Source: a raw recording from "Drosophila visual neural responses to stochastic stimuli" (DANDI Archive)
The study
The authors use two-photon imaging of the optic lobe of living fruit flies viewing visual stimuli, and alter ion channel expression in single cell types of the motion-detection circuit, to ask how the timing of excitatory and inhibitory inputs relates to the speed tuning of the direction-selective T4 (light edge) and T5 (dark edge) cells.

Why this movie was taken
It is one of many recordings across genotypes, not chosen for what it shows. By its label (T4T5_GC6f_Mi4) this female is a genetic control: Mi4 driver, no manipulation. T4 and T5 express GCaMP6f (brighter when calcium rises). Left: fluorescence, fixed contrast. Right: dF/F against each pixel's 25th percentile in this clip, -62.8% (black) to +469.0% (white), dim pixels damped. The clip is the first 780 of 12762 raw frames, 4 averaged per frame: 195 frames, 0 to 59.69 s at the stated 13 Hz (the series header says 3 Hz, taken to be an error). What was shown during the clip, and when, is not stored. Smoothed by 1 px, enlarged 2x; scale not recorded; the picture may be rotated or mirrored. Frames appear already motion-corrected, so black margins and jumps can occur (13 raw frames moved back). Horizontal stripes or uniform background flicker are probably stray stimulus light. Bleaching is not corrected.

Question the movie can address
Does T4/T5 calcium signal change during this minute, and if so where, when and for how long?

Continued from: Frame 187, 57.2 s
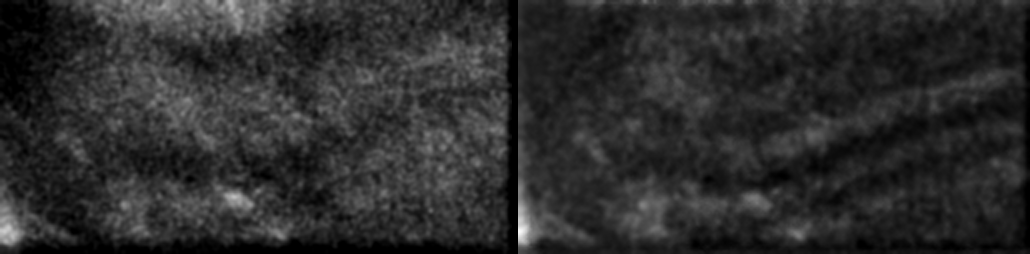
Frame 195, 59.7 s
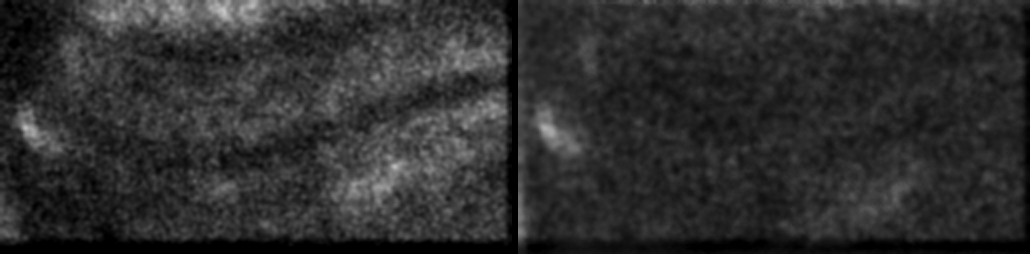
T4 and T5 repeat the first response of the clip. The corner process, the small spots below the dark gap and then the elongated stretch farther in light up in the same places and order as from 8 to 10 s, about 49 s later, again while the background rises. The spots remain at 57.5 s with the bands sharp. By 58.5 s a chain of terminals is bright, by 58.8 s its outer part is fading, and by 59.4 s the strongest signal is the elongated stretch. Spontaneous bouts would hardly reproduce this pattern, so the cells are almost certainly following a repeated stimulus, probably the same light edge moving the same way, with T4 as the main responder. The broad band responds only weakly and recovers first, as it did before.

At 59.7 s the lower stretch drops by more than half within 0.3 s, faster than GCaMP6f usually decays, and the bands soften, so a depth change probably exaggerates the fall. The process beyond the rounded end appears at the same moment. In the first pass the outer rim lit up at about this stage, as the elongated stretch faded, so this is probably a real response and the start of the next inward wave, but the clip ends before this can be checked.

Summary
T4 and T5 compare signals from neighbouring points in space. Excitation and inhibition arriving with suitable delays depolarise the cell, calcium enters, and GCaMP6f brightens. In this control, small groups of processes, probably lobula plate terminals, responded in bouts tied to changes in background light.

The background rose or fell by nearly the same amount in bright and dim tissue, so it is probably stray light from the screen. Three other control recordings show it rising and falling at similar times. The screen seems dark until about 8 s, brightens to 13 s, darkens from about 21 to 28 s, brightens again from 32 to 38 s, darkens from 46 to 52 s, and brightens from 56.5 s. Activity moved inward during the first two changes and outward during the next two, and from 57 s the first pattern repeated about 49 s after it began. This fits light and dark edges crossing the retinotopic map one way and then the other, exciting mainly T4 and T5 in turn.

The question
Yes, T4/T5 calcium changes, and where, when and for how long are fairly clear. Strong bouts occupy about 8 to 14, 21.5 to 27.5, 32.5 to 40.3, 45.5 to 51.5 s and 57 s to the end. Compact patches in the broad band and below the dark gap rise far above rest while the gap moves little (12.0 to 13.2, 25.2, 34.5 to 35.1 and 37.5 s). A swept site is usually active for about a second or less; broad-band clusters last three (37.2 to 40.3 s), and a group below the gap builds for over two (48.6 to 50.8 s). The broad band also keeps a weak signal, about an eighth to a sixth of its peak, while the screen seems bright (15 to 20 and 41 to 45 s). Frames at 3 to 7, 29.5 to 32 and 52.3 to 56.0 s give the resting contrast. Movement and focus changes blur some onsets and offsets (38.5, 40.3, 59.7 s) and make long ridges unreliable. Layer cannot be named, and T4 versus T5 is only inferred from the background.

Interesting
First, two neighbouring strips below the gap prefer opposite sweeps. The strip at the field edge responds roughly three times more strongly to inward sweeps, light or dark (12.6, 24.9 s). The one beside the gap prefers outward sweeps, by about three to five times (34.8, 47.4 s). They may be adjacent layers with opposite preferred directions. I am fairly sure of the difference, less of the layers; each direction was sampled once per contrast. Edges in four directions with a layer marker would test it.

Second, the corner process lights up at the start of each brightening (7.7, 32.3, 56.6 s), whichever way the sweep then runs, but not when the screen darkens. It may be a light-increase response with little direction selectivity, or lie where every light edge enters. I am sure of the timing, unsure of the cell part. Flashes and single edges would separate these.

Third, some terminals stay active after the background levels off (37.5 to 40.3 s, and weakly from 15 to 20 s). This could be steady excitation or a slow part of the stimulus outside the stray-light path. Synchronised stimulus records, with a calcium-insensitive marker for movement, would decide.

